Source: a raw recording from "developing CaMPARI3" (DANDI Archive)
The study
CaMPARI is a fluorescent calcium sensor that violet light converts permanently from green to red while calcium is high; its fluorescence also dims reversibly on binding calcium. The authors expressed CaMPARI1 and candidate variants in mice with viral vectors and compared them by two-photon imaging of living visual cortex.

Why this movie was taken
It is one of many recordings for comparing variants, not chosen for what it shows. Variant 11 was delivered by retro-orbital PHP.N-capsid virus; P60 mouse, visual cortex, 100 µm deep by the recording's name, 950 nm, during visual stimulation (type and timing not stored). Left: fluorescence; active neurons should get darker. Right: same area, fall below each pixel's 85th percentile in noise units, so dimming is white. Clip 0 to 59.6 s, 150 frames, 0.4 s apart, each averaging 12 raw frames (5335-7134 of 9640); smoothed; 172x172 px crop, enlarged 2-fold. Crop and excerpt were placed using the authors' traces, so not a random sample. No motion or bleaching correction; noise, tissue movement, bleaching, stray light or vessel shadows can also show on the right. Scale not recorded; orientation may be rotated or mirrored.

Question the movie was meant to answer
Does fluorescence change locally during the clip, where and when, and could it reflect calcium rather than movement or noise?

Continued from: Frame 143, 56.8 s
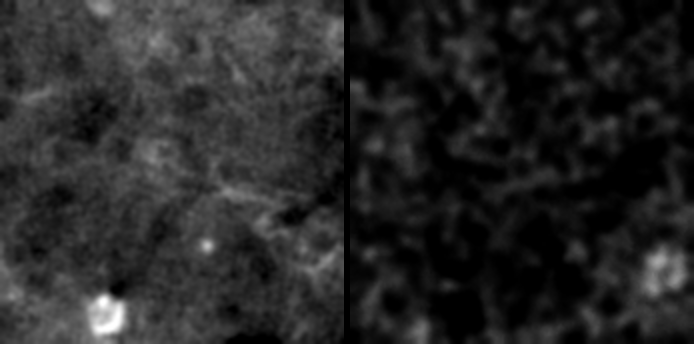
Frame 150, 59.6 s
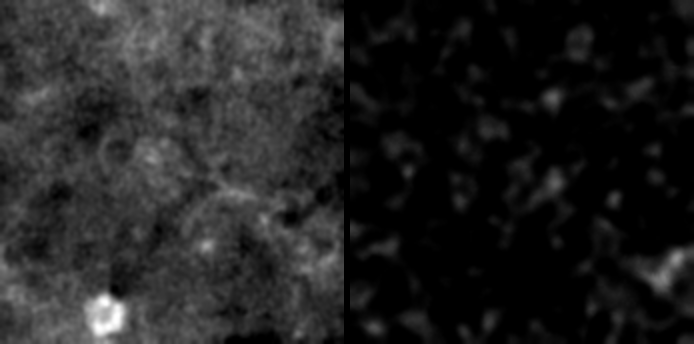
The neuropil's broad dimming peaks around 57.2 to 57.6 s, a little over 3%, and clears over the next two seconds to about 1%. Calcium clearance in axons and dendrites could do this, as could the end of a change in light shared by the field. A faint ring beside the central bright neuropil, probably a weakly expressing cell, emerges from 58.4 s and is clear by 59.6 s, but such rings come and go within the noise, so this does not establish refocusing.

The looped structure stays 4 to 6% down as its surroundings recover, but its ring of dimming breaks down after 57.2 s and narrows by 59.6 s to a bent band along the strand. The ring at 56.8 s is therefore poor evidence for cytoplasmic calcium, and a long, drifting deficit fits a strand slowly leaving focus or bleaching at least as well. Dimming near the long process, strongest at 57.6 to 58.4 s, breaks up and is equally ambiguous.

The ringed cell dips by a further 1 to 2% with the neuropil and returns, with no soma-shaped dimming. Its dips peaking at 10.4, 32.4 and 37.6 s remain the clip's best, though unproven, candidates for calcium activity.

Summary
In superficial visual cortex, neurons and their processes carry a CaMPARI variant. Spikes open voltage-gated calcium channels, calcium-bound sensor dims, and pumps and exchangers then clear the ion so brightness returns. One strongly expressing cell body, with sensor around a darker, probably nuclear centre, was the best candidate for activity. It dimmed by about 5% at 2.0 to 4.0 s and 7% at 9.6 to 11.2 s (peak 10.4 s), then for longer at 31.6 to 35.2 s (8%, peak 32.4 s) and 36.4 to 40.8 s (9%, peak 37.6 s). Later dips, including 45.6 s, followed the surrounding tissue.

The neuropil repeatedly dimmed and recovered within a few seconds, notably around 22.8, 25.4, 30.4, 42.6, 45.6 and 57.4 s, by 2 to 5%. All parts of the field fell together, nearly in proportion to their brightness, without sideways movement or general blurring. At 25.2 to 25.6 s one small bright element dimmed by about 12%. A looped structure, probably a weakly expressing cell or a bent process, dimmed at 37.6, 43.2, 47.2 and 52.0 s, and stayed 3 to 4% lower than the neuropil thereafter.

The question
Partly. Fluorescence does change locally. The ringed cell gives the best case for calcium: its dimming fills the soma, exceeds that of its surroundings by 4 to 6% at 10.4, 32.4 and 37.6 s, outlasts the neuropil's, and reverses, while its outline and dark centre stay in place. Similar-sized patches of neuropil rarely differ from their surroundings by more than 2%. The small element at 25.6 s and the looped structure also dim locally, but each is small, and the loop's lasting deficit fits slow axial drift or bleaching as well as calcium. The broad dimming is ambiguous: it looks like a shared change in brightness rather than defocus, which could be common activity or a change in light, such as blood absorption. Without stimulus times, an independent calcium signal or a depth reference, no event is proven to be calcium.

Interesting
1. The ringed cell's longest dimmings came close together, separated by incomplete recovery, and none followed convincingly. This could reflect clustered firing, changing arousal or stimulus preference, and slow calcium release by the sensor could lengthen each dip (CaMPARI1 unbinds more slowly than CaMPARI2; PMC6202339). Confidence is low to moderate, from one cell in one minute. Aligning traces to stimuli over many trials, with simultaneous electrical recording, would test it.

2. The neuropil dimmed repeatedly and the ringed cell dipped with it. Shared axonal and dendritic input could do this, but calcium-insensitive GFP also changes brightness in mouse visual cortex during gratings and locomotion, probably through blood absorbing light (PMC12119086). Another recording from this mouse shows smaller synchronous fluctuations. Confidence in the fluctuations is high, in a neural origin low. A calcium-insensitive marker and recorded behaviour would separate these, and local synaptic blockade would test the input.

3. The ringed cell is far brighter than the faint rings nearby. This could mean uneven viral delivery or expression, different cell types, or ring cells partly out of focus. Confidence is moderate for the difference, low for its cause. Imaging through depth, then staining for cell type and counting viral genomes, would help.

